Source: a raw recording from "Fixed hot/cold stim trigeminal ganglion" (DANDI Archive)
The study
The authors use two-photon calcium imaging in larval zebrafish while flowing water is warmed and cooled in a fixed sequence, and ask how neurons of the trigeminal ganglion (head somatosensory neurons) and lateral hypothalamus respond to hot and cold.

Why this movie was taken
It is one of many, with several planes per fish, each with its own run; nobody chose it for what it shows. Fish 80, 5 days old, nac -/-; Elavl3-H2B:GCaMP6s: neuronal nuclei brighten as calcium rises. One panel, one plane (index 4) aimed at the trigeminal ganglion; neighbouring brain and ganglia may be in view, and no structure is labelled. The file name says 'vglut', possibly a second label. 0-1073 s, 198 frames, each averaging 5.4 s, so faster changes are blurred. 0.434 µm per pixel, field about 167 µm; fixed contrast, smoothed, no motion or bleaching correction for this clip. Sideways or depth shifts can mimic activity. Water: about 25 °C at start; 19 at 78 s; 25 at 106 s; 30 at 167 s; 33 at 231 s, warm to about 321 s; 18-19 from 414 to 509 s; about 25 from 545 to 624 s; 32 from 661 to 730 s; 25 at 866 s; 18-19 from 922 to 980 s; 28 at 1009-1025 s; 25.5 at 1053 s; 31 at the end.

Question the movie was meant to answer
Does nuclear calcium signal in this plane change with water temperature, and if so in which cells and when?

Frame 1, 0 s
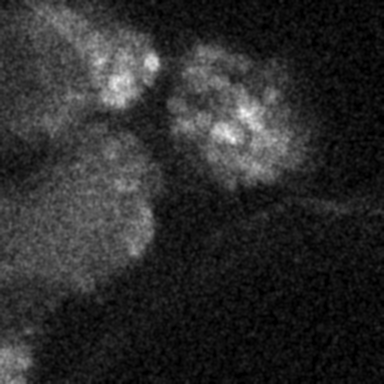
The compact cluster of neurons lying outside the brain, separated from it by a dark gap, is probably the trigeminal ganglion. Its cells would send one branch to the head skin and another into the hindbrain. The anterior lateral line ganglion lies close to it (PMC10423815), so some of these cells could belong there. The broad, dimmer tissue beside it is probably brain, and the smaller cluster at the brain's edge could be brain or another ganglion; nothing here is labelled. In other vertebrates, trigeminal endings carry temperature-gated channels that depolarise the neuron when the skin warms or cools. Spikes then open voltage-gated calcium channels, and calcium reaching the nucleus brightens H2B:GCaMP6s, which in other work fades with a decay time of about 3.5-4 s (PMC8154985). At 5.4 s a frame, even a strong burst should therefore fade within a few frames. The coming water sequence tests which neurons follow warming, cooling, or the change itself, and whether brain cells respond too.

The water is at about 25 °C, so this is the baseline before the first cooling. Most ganglion neurons show a moderate, uneven signal, with two brighter patches near the middle of the cluster; one compact nucleus and a group of cells in the smaller neighbouring cluster are also bright. Those cells may hold more resting calcium or be firing spontaneously, but heavier expression, overlapping nuclei or a second label would look the same in one frame. Only change over time can separate these.

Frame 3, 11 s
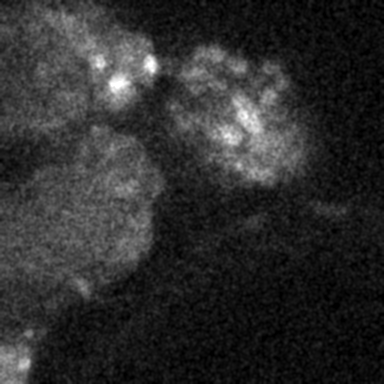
The tissue has most likely shifted in depth, so the plane now cuts a slightly different set of cells; the water is still near 25 °C and gives the neurons no thermal reason to respond. Over 11 s the ganglion neurons on the brain-facing side fade while separate nuclei come into view at the opposite, outer edge. The brain's outline and the thin process beyond the ganglion change in step, and calcium could not reshape those.

In the smaller cluster at the brain's edge, two nuclei become brighter and more compact as the diffuse group around one of them dims. Spontaneous firing could add to this, since nuclear GCaMP6s can rise within seconds, but cells coming into focus explain it as well. The two bright patches of ganglion neurons persist through the shift, one now an elongated group, which still fits high resting calcium or strong expression. The first frame is therefore a poor baseline for single cells; it would be safer to take one once the plane settles, before the cooling.

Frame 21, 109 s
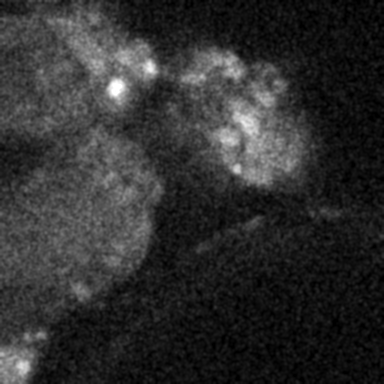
The main event of this interval is a brief shared burst in the ganglion just as cooling begins. At 33 s, with the water near 23.7 °C, more than ten nuclei brighten together within one 5.4 s frame, mostly in the half of the ganglion farthest from the smaller cluster, where mean signal rises about 28%. Brain tissue rises only about 4%, the tissue does not jump sideways, and the extra signal halves within one frame, as nuclear calcium would after a short volley. The neurons probably fired together, but a single burst cannot say whether cooling, touch or a movement caused it.

No ganglion neuron then shows a convincing graded cooling response. As the water falls to 19 °C and returns to 25 °C, the two bright patches persist with no clear rise at the coldest point. A nucleus at the outer edge is brighter from about 20 to 100 s, through the cold, but it was already visible in warmer water. Brain-facing neurons are more visible around the cold period and then fade, and a small nucleus at the ganglion's far margin disappears and returns as the process beyond sharpens. That pattern fits tissue drifting back and forth in depth, so slow changes here are unreliable.

In the smaller cluster, the dimmer, brain-side nucleus stays visible through 60 s, fades as the water nears 19 °C, and has not recovered. Cooling may have reduced its firing, but loss of focus is also possible.

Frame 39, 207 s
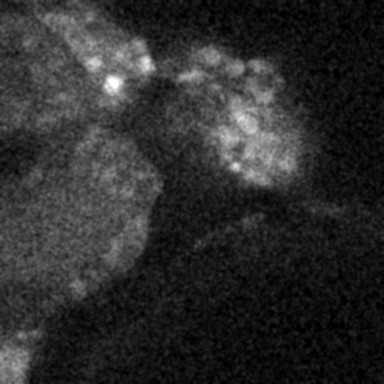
Two adjoining ganglion neurons, in the group nearest the smaller cluster, fire strongly just after the cold step ends. One nucleus begins to brighten by 109 s, as the water returns to about 25 °C, reaches almost five times its resting signal at 120 s and fades back by about 141 s; its neighbour brightens with it. The tissue is drifting in depth as this starts, but the fade over four frames with surrounding nuclei in place fits calcium better than focus. Rewarming probably triggered it: in two other recordings of this fish, from other planes, ganglion neurons also burst at 120-125 s. It could be a rebound after cold or a response to warming itself.

In the smaller cluster, the brain-side nucleus that faded during cooling stays dim for more than half a minute at 25 °C. It emerges around 158-174 s as the water nears 30 °C, and remains visible at 207 s, at roughly 31 °C. If this is calcium, the neuron may follow warming. General brain fluorescence drifts slightly down in warmer water, so a temperature effect on the indicator would not produce this rise.

The ganglion neurons show no clear common response to the later warming. Their two central patches lose contrast, while another nucleus becomes distinct at the outer edge. The tissue has also moved about 1 µm, so a depth shift could explain these changes and the candidate's return.

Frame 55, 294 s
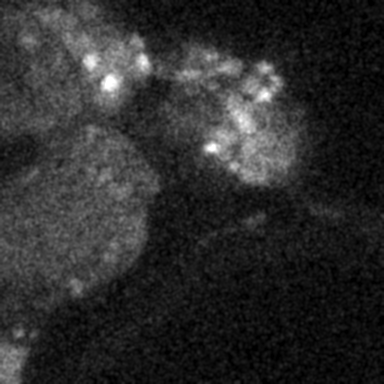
A few neurons now give the best candidate heat responses so far, as the water reaches and holds about 33 °C. At the ganglion's brain-facing margin, one nucleus doubles its signal at 218 s and nearly triples by 240 s, falls back to baseline by 251-256 s, then returns at 261 s and reaches about four times baseline at 294 s. A small nucleus close beside it stays sharp through the dropout, so a pause in firing is more likely than a loss of focus. At the ganglion's outer edge, a group of nuclei stays dim until about 267 s, roughly doubles by 278 s and remains bright at 294 s. Most neighbours do not follow, so these are selective calcium rises: prolonged heat may sustain firing while nuclear calcium accumulates.

In the smaller cluster, a nucleus beside the brightest one brightens abruptly at 234 s, about 20 s after the water passes 32 °C. It reaches about three times baseline at 251-261 s and has lost most of that by 294 s, while the water is still warm. Its three bright neighbours keep their size and brightness, so this looks like a transient, adapting heat response rather than a passing plane. The brain-side candidate stays bright throughout, consistent with warm sensitivity; cooling remains the test.

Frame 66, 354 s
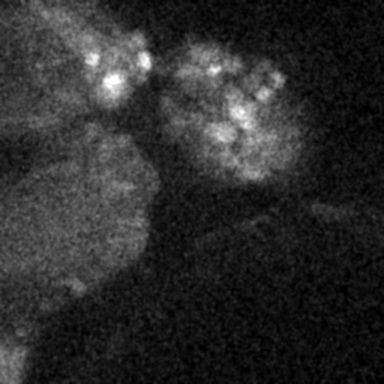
The brain-facing ganglion neuron switches off as the water starts to cool. Its nucleus holds at about four times baseline through 332 s, past the end of the warm plateau at about 321 s, then falls to three at 338 s, less than two at 343 s and near baseline by 354 s. That decline over three to four frames matches nuclear GCaMP6s clearing after firing stops, so the neuron keeps its case as a heat responder. Its neighbours also change shape at 343 s, and a small nucleus beside it is lost in the same step, so a shift in depth probably hastens the loss.

The outer-edge nuclei decline more slowly: both stay near twice their resting signal through most of the warm period, and the upper one is lost by 349 s, shortly after cooling begins. This timing also fits heat-driven firing followed by calcium clearance, although focus remains possible.

By 349-354 s a small nucleus becomes bright in the group nearest the smaller cluster, at about 28 °C. It could be a cooling-activated neuron, or one entering the plane.

In the smaller cluster, the brain-side candidate stays bright through early cooling. Either its calcium clears slowly or the water has not yet cooled enough; the coming 18-19 °C period is the stronger test.

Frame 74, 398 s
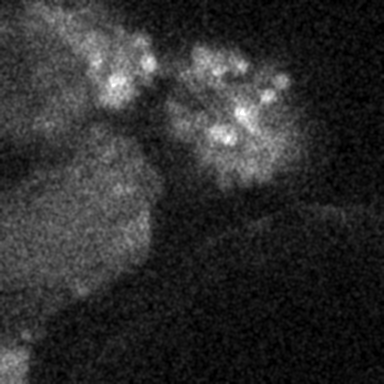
Cooling coincides with sustained activity in at least one ganglion neuron. The small nucleus that appeared in the group nearest the smaller cluster stays at about three times its warm-water signal from 354 to 398 s, as the water falls from about 28 to 20 °C, and a second nucleus in the same group becomes clearer by 392-398 s. These could be cooling-activated neurons. Two nuclei at the outer edge also become rounder and clearer, and the lower central patch brightens around a compact nucleus. However, the tissue has moved about 1 µm and the ganglion's far margin has changed shape, so a new depth could contribute to all of these. Persistence into the cold plateau and decline on rewarming would favour calcium.

In the smaller cluster, the brain-side candidate passes the first part of its cooling test. Its nucleus is distinct until about 370 s, then dims and is diffuse by 398 s, before the 18-19 °C plateau. The neighbour on the ganglion-facing side stays bright, so a general temperature effect on the indicator is unlikely. Less firing followed by nuclear calcium clearance would fit, and this is its second fade during cooling. However, the cluster's largest nucleus also becomes less compact, so defocus could contribute.

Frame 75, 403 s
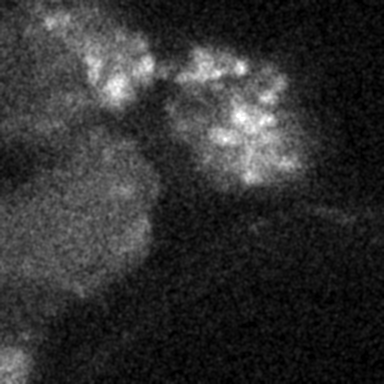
Many ganglion neurons fire together as the water approaches 18-19 °C. Within one 5.4 s frame about twenty nuclei brighten, including one beside the upper central patch that more than doubles, others through the far half and at its margin, and the group nearest the smaller cluster. Mean ganglion signal rises about 25% and its far half about 50%, while brain tissue changes by about 1%. Signal is gained at many nuclei with almost none lost elsewhere, and the two central patches keep their brightness, so a shared calcium burst explains this better than a change of plane. The far-half nuclei are largely those that burst at 33 s.

The tissue also jumps sideways by almost 1 µm, several times the usual step, so the fish probably moved. Touch on the skin can excite trigeminal neurons, and water flow can excite those of the neighbouring anterior lateral line ganglion (PMC10423815). Movement could therefore drive the burst; equally, cold-evoked firing could have triggered the movement.

In the smaller cluster, the brain-side candidate rises by only about a tenth, far less than the ganglion, so it says little about its temperature response.

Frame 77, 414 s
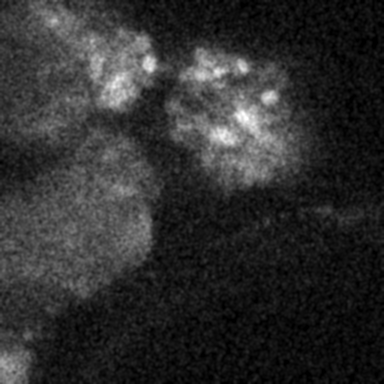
The ganglion's shared burst at 403 s fades as nuclear calcium clears. The extra signal falls to about half in one frame and a third in two. The nucleus beside the upper central patch declines steadily, from about two and a half times its earlier level at 403 s to one and a half at 414 s, and the far-margin nuclei return nearly to baseline by then. In other work this reporter decays in about 3.5-4 s (PMC8154985), so the loss is not too fast for calcium. The brain tissue keeps its earlier pattern, which argues that the same cells have stayed in view.

The brightness that remains is not the burst alone. The group nearest the smaller cluster is still brighter than before cooling, with three nuclei at roughly two to three times their signal in warm water, as the water reaches 18-19 °C. An outer-edge nucleus and the lower central patch also stay bright. The first group may contain cold-activated neurons, although a slow change of depth could contribute; the plateau will test whether they adapt or persist.

In the smaller cluster, the brain-side candidate becomes diffuse as the largest nucleus loses compactness, while the ganglion-facing nucleus sharpens. Its signal therefore seems to follow the plane at least as much as the temperature.

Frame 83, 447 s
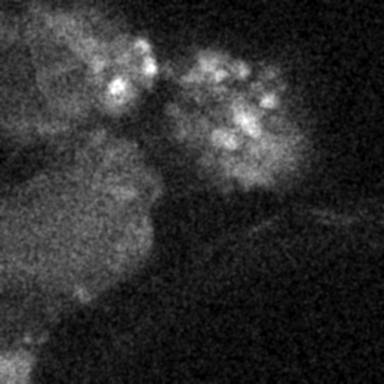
The group of ganglion neurons nearest the smaller cluster stays active as the water holds at 18-19 °C. Three of its nuclei remain at roughly two to three times their warm-water signal through about 440 s, with no further burst. They may be cold-activated neurons firing steadily; in two other planes of this fish, the corresponding part of the ganglion brightens by more than half in the same cold period. Depth still differs here from the warm frames, so some of the difference may be focus. The rest of the ganglion shows no common response: the outer-edge nucleus persists without a clear rise, and the lower central patch is slightly dimmer.

In the smaller cluster, the largest nucleus changes from a diffuse glow to a compact, bright spot over about 20 s, clearest from 436 s. It was also compact in warmer water until about 370 s, and over the same period the ganglion's brain-facing flank fades, the brain's edge gains a notch and the process beyond sharpens. Slow return of focus is therefore more likely than cold-driven calcium loading. The brain-side candidate shows only a faint spot as the largest nucleus sharpens, so the two do not simply share focus; reduced firing in the cold remains possible.

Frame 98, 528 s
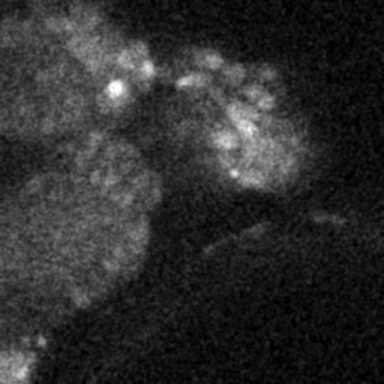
The cold plateau reveals two kinds of ganglion response. The group nearest the smaller cluster adapts: its bright nuclei fade from about 452 s and are close to their warm-water signal by 490 s, although the water is still at 18 °C. Cold-driven firing may be subsiding, though slow drift could add to the fade.

At the outer edge, beyond the nucleus I had been following, another neuron does the opposite. Its nucleus starts to rise at about 460 s, is almost six times its later baseline by 490 s and holds there through 512 s. The two central patches and the process beyond barely change as it brightens, so a calcium rise is fairly convincing. The same spot was moderately bright before and during the first cold step and during cooling to this plateau, so the neuron is not active only in cold. It falls over 517-528 s as the water rewarms past about 22 °C, slowly enough for calcium to be clearing. The loss is less certain than the onset, because by 528 s the process has a new outline and a small spot has appeared at the far margin.

The elongated site nearest the smaller cluster brightens from about 490 s into rewarming, which slow calcium accumulation or drift could explain. The smaller cluster's largest nucleus stays compact throughout, and the brain-side candidate shows no clear return.

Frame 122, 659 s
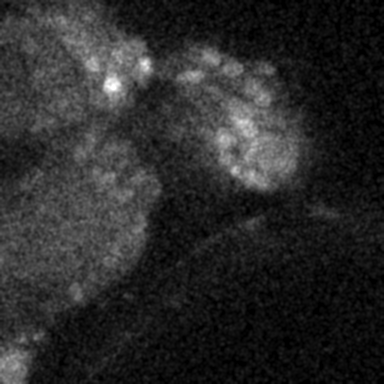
A shared burst in the ganglion breaks the quiet at 610 s, with the water steady near 25 °C. Within one frame, several compact nuclei in the far half brighten together, close to doubling, while brain tissue rises only about 2% and the tissue has not yet jumped. These are largely the nuclei that burst at 33 and 403 s. They dim sharply by 615 s, as nuclear calcium would after a short volley, when the tissue does jump by almost 1 µm. The neurons may therefore have fired just before or during a movement, and no temperature change is needed to start it.

The elongated site nearest the smaller cluster is two-lobed and brightest at 615 s, then fades over about 20 s; the burst and the shift could both contribute. Through warming to 32 °C the ganglion shows no common heat response. By 659 s the outer-edge nuclei look crisper while the central patches are slightly dimmer, which favours refocusing after movement of 1-2 µm.

The brain-side candidate in the smaller cluster is visible again from about 610-626 s, with the water still at 25 °C, and is distinct at 659 s, near 32 °C. Heat could sustain it, but its return coincides with the jump, so it may simply have entered the plane.

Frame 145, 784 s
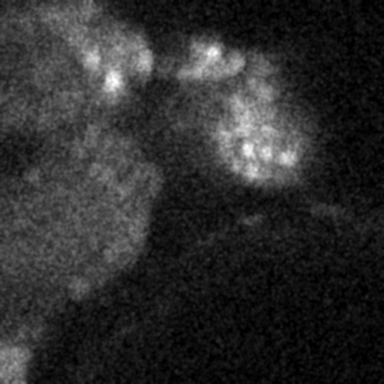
A neuron in the smaller cluster repeats its heat response. The nucleus beside the brightest one, which brightened 20 s into the first 33 °C period, brightens abruptly to about three times baseline at 708 s, dips near 724 s, and stays at about two and a half times from 741 to 757 s. It fades as the water cools below 31 °C. Its bright neighbours, including the brain-side candidate, keep their form, so a selective calcium rise fits better than a passing plane. Firing begins about 45 s into the heat and is uneven, which suggests slow recruitment rather than direct tracking of temperature.

The ganglion neurons show no shared response to the heat. The brain-facing neuron that was so bright in the first, slightly hotter period stays dark, and most other nuclei hold their brightness through 763 s.

At 784 s, as the water cools through about 28 °C, many ganglion neurons brighten together within one frame. Several compact nuclei in the far half nearly double and the group nearest the smaller cluster becomes bright and continuous; ganglion signal rises about 18% while brain tissue changes by about 1%. These are again largely the nuclei of the earlier bursts, so synchronous firing is likely. The tissue jumps more than 1 µm in the same frame, so movement probably accompanies it, and the changing process beyond shows that the plane shifts as well.

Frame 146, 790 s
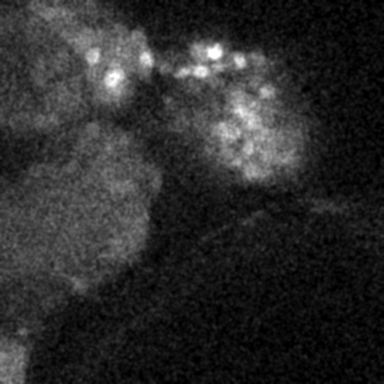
The ganglion's synchronous burst is fading at 790 s, while one part of it is still bright. The compact nuclei of the far half lose more than half of their extra signal within one 5.4 s frame, which fits the few-second decay of this reporter after firing stops. The group nearest the smaller cluster resolves into several separate, bright nuclei, and another stands out at the outer edge. Those neurons may have fired longer or later than the far-half cells.

Movement complicates this. The tissue shifts a further 0.8 µm in the same direction as the previous step, so it has moved about 2 µm in all and has not returned. Brain texture also changes, which means a somewhat different depth is now in view, and some of the newly sharp nuclei could have entered the plane. The burst therefore comes with a real displacement, larger than at 403 s. Movement could have driven the firing through touch or water flow, or cooling could have triggered both; this event cannot separate them, and no cooling response is established.

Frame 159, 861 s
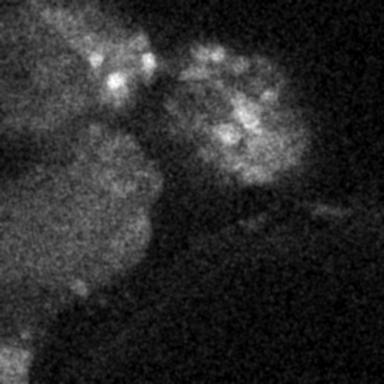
The ganglion neurons settle after the burst. By 795-801 s the far-half nuclei are back at baseline and the bright nuclei nearest the smaller cluster have lost most of their extra signal, as calcium would clear. The tissue stays about 2 µm from its earlier position and the brain-facing flank and central patches are better defined, so the new arrangement is a lasting change of plane.

From 801 to 861 s the ganglion holds much the same pattern while the water cools toward 25 °C. A nucleus in the group nearest the smaller cluster remains at nearly twice its signal during the heat. In two other planes of this fish, the same part of the ganglion is also raised by about a quarter at this stage, so some neurons here may be active once the heat ends; the changed plane leaves this uncertain. The central patches stay bright, which suggests resting calcium or strong expression.

In the smaller cluster, the brain-side candidate is weak until about 828 s, then clearer from 839 s despite further cooling, opposite to what a warm-sensitive neuron should do. The largest nucleus also becomes more compact over this time, so slow refocusing probably explains both.

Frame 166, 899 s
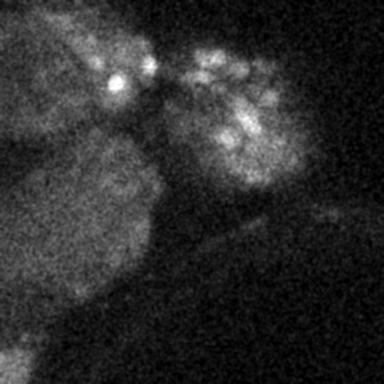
The neurons show no abrupt response as the water begins its last descent toward 18-19 °C, but a few nuclei drift in opposite directions. In the smaller cluster, the brain-side candidate weakens unevenly from about 866 s and is dimmer by 899 s, while the largest nucleus stays bright and compact and the ganglion-facing one persists. This is its third fade during cooling, so reduced firing and slow nuclear calcium clearance regain some support, although its 839-861 s rise was also during cooling.

In the ganglion, the elongated site nearest the smaller cluster and the nuclei around it become modestly clearer, mainly at 893-899 s. Early cold-evoked firing could do this. However, the brain-facing flank fades over the same interval, the lower central patch narrows, the process beyond is redrawn, and the tissue moves about 1 µm. Slow depth drift therefore remains a simple explanation for both trends. A cold response would gain support if these nuclei kept rising through the plateau while the anatomy held still.

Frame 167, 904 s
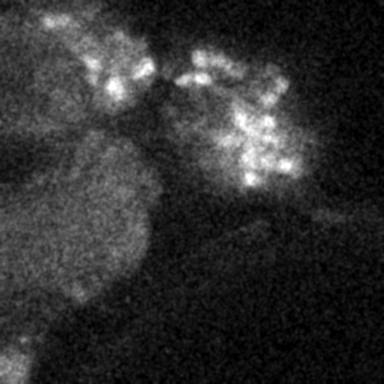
Many ganglion neurons fire together within one 5.4 s frame as the water nears 20 °C, in the strongest burst of the movie. Compact nuclei brighten through the far half, including two at its margin, along with an outer-edge nucleus and several in the group nearest the smaller cluster. Mean ganglion signal rises by a third and its far half by almost two thirds, while brain tissue changes by about 2%. The two central patches keep their brightness beneath the new nuclei, and most of the far-half nuclei are those that burst at 33, 403, 610 and 784 s. A recurring set of neurons gaining signal, with almost none lost, is much better explained by calcium entry than by a new plane.

The tissue again jumps by nearly 1 µm, so a movement probably accompanies the firing. Because similar bursts came just after cooling began (33 s), in falling water (403 and 784 s) and in steady 25 °C water (610 s), cooling is not required. It may make movement, and the touch or flow it produces, more likely.

In the smaller cluster, the brain-side candidate rises by only about a seventh, too little to bear on its temperature response.

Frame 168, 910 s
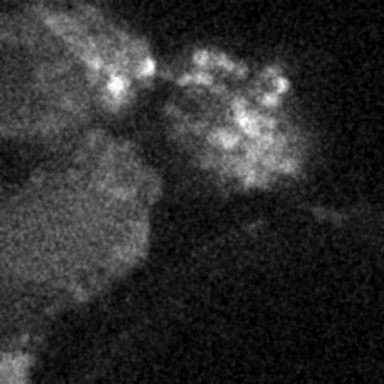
The burst is already fading while the water is still cooling. The ganglion's extra signal falls to about two fifths within one 5.4 s frame, and the far-half nuclei, including both at the far margin, dim into a diffuse glow. This is the rate expected of the nuclear reporter, which decays in about 3.5-4 s (PMC8154985), so rapid loss is no argument against firing. The elongated and lower central patches stay at the brightness they had during the burst and stand out again as the cells around them dim. Remaining glow in the far half probably includes calcium not yet cleared, with some out-of-focus light.

The outer-edge nuclei behave differently: one continues to rise as the others fall, to about seven times its quiet-period signal. It is the site that brightened late in the first long cold plateau, so it may be starting a second, longer period of firing in the cold. A small change of plane after the jump could contribute, and the plateau will show whether it lasts.

In the smaller cluster, the brain-side candidate changes little, the ganglion-facing nucleus narrows and the largest stays bright and compact.

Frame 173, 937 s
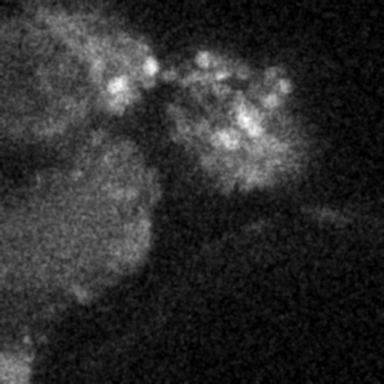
The ganglion's shared burst is over by about 920 s, but a few neurons stay active as the water reaches 18-19 °C. At the outer edge, the nucleus that brightened late in the first plateau falls from its peak at 910-915 s yet settles, rather than switching off: from 926 to 937 s it holds at about four to five times its signal in the warm periods. This is its second bright spell in cold water, so it is the best candidate for a cold-activated ganglion neuron, although the burst started this one.

In the group nearest the smaller cluster, a compact nucleus becomes distinct by 926 s at about twice its warm-water signal, and another nearby nearly trebles over the same frames. The group was also bright at the start of the first long plateau. These could be cooling-activated cells, and they should adapt within the plateau if they behave as before.

The brain-facing flank re-emerges from 915-920 s and a small nucleus becomes visible between the ganglion and the smaller cluster, so some change of depth accompanies these trends. The central patches hold their shape. The brain-side candidate sharpens briefly at 920 s, then dims, giving no steady temperature response.

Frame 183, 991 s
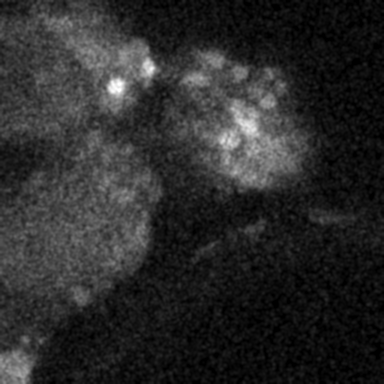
The ganglion neurons sit through the cold plateau without a shared burst, while two responses repeat from the first plateau. The outer-edge nucleus holds at four to five times its warm-water signal until about 975 s, then declines as the water rewarms from 18 to 23 °C, as it did before. Its neighbours and the central patches do not follow it closely, so this is probably sustained firing in the cold, with calcium clearing on rewarming.

In the group nearest the smaller cluster, the bright nuclei fade within the plateau: the compact one blurs at about 948-953 s and is near its warm-water signal by 964-975 s. This also happened in the first long plateau, so these neurons may respond to cooling and then adapt, rather than fail as cold-activated cells. The brain-facing flank fades over the same frames, so drift in depth may exaggerate the decline.

In the smaller cluster, the largest nucleus becomes compact and brighter, clearly by 975 s, as the glow beneath it wanes. It did much the same at 447 s while the flank faded and the process sharpened, so cooling may shift the tissue reproducibly. The brain-side candidate does not return. At 991 s the elongated central patch is dimmer while the lower patch looks rounder; refocusing fits this mixture better than a response to warming.

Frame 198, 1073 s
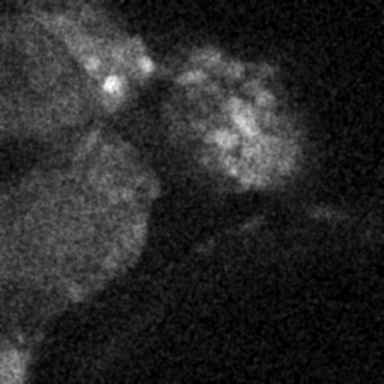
The outer-edge neuron completes its second cold response: its nucleus reaches baseline by about 1002 s as the water passes 26 °C and stays dim to the end. The nuclei nearest the smaller cluster also stay at their warm-water level. The heat-responsive neuron of the smaller cluster does not brighten, but this warming holds only near 28 °C, below the 32 °C or more at which it fired.

The ganglion neurons show no shared warming response, apart from a slight brightening of the far half at 1057 s with a small tissue shift, too weak to interpret. The lower central patch loses its form by 1002 s and re-forms later, while outer-edge nuclei blur by the end.

The brain-side candidate in the smaller cluster reappears out of step with warmth. It is indistinct at 28 °C, emerges by 1046 s as the water cools toward 25.5 °C, and is clear at 1073 s, at 31 °C. The boundary beside this cluster sharpens too, and the tissue moves about 1 µm, so refocusing is at least as likely as calcium. The largest nucleus stays bright throughout, with no clear loss on rewarming.

Across the movie, shared bursts and a few repeated single-cell changes are real candidates for activity, but depth drifts with temperature here. Motion-corrected volumes and repeated trials would be needed to assign them firmly.

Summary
Trigeminal ganglion neurons carry temperature and touch signals from head skin to the hindbrain. Spikes admit calcium, which reaches the nucleus, where H2B:GCaMP6s reports it and fades with a decay time of about 3.5-4 s (PMC8154985). Here the cluster outside the brain, probably the ganglion, showed uneven nuclear signal throughout, with two central patches usually bright. Its clearest activity was a series of shared bursts at 33, 403, 610, 784 and 904 s. Many nuclei brightened within one frame, largely the same far-half cells each time; ganglion signal rose by 13-33% while brain tissue rose by 1-4%, and the extra signal faded over the next few frames. All but the first came with a tissue jump of about 1 µm, in the same frame or the next, so movement probably accompanied firing. Slower, single-cell changes included a pair of nuclei just after the first rewarming (120 s), a brain-facing neuron in 33 °C water (218-338 s) and an outer-edge neuron in both long cold plateaus. In the smaller cluster at the brain's edge, one nucleus brightened in both 32-33 °C periods, while the largest stayed bright almost throughout. Depth drifted slowly over the run, partly in step with temperature.

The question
The movie answers partly: some cells change with temperature, and the strongest shared signals do not require a temperature change. The best heat candidate is the smaller-cluster nucleus that rose two- to threefold at 234-272 and 708-757 s but not at 28 °C. A brain-facing ganglion neuron rose about fourfold in the first heat only. The best cold candidate is the outer-edge ganglion neuron, bright at 474-517 and 904-986 s and lost on rewarming both times, though it was also moderately active at other temperatures. Nuclei nearest the smaller cluster were brighter during cooling and early cold (about 350-450 and 900-950 s), then faded within each plateau; in two other planes of this fish the same region brightened by more than half in the first long cold period. The brain-side candidate in the smaller cluster was often brighter in warm water but also rose during cooling (839-861 s), so focus may explain it. General brain fluorescence fell by about 0.7% per °C of warming, too little to explain these cells. Slow changes remain provisional without depth correction.

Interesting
1. Shared ganglion bursts came with cooling water at 33, 403, 784 and 904 s, but also in steady 25 °C water at 610 s. In other work touch excites trigeminal neurons, and water flow excites those of the anterior lateral line ganglion, which lies next to them (PMC10423815), so self-movement could drive the bursts, or firing could trigger movement. The bursts are fairly certain, their cause and the identity of the ganglion are not. Tail tracking, a paralysed fish and anatomical markers would separate these.

2. One outer-edge ganglion neuron brightened late in the first long cold plateau and stayed bright through the second. This could be cold activation, possibly favoured by the burst at 904 s. Confidence is moderate: it repeated, but the cell was also active earlier and the plane drifts. Repeated cold steps with volumetric imaging, before and after blocking candidate cold-sensing channels, would test it.

3. One smaller-cluster neuron fired about 20-45 s into each 32-33 °C period and not at 28 °C, while its bright neighbours stayed steady. It may need sustained or stronger heat, as a cell integrating sensory input would. Confidence is moderate, with two repeats. Graded heat steps of different lengths, and silencing ganglion input, would show whether it has a threshold and where its drive comes from.

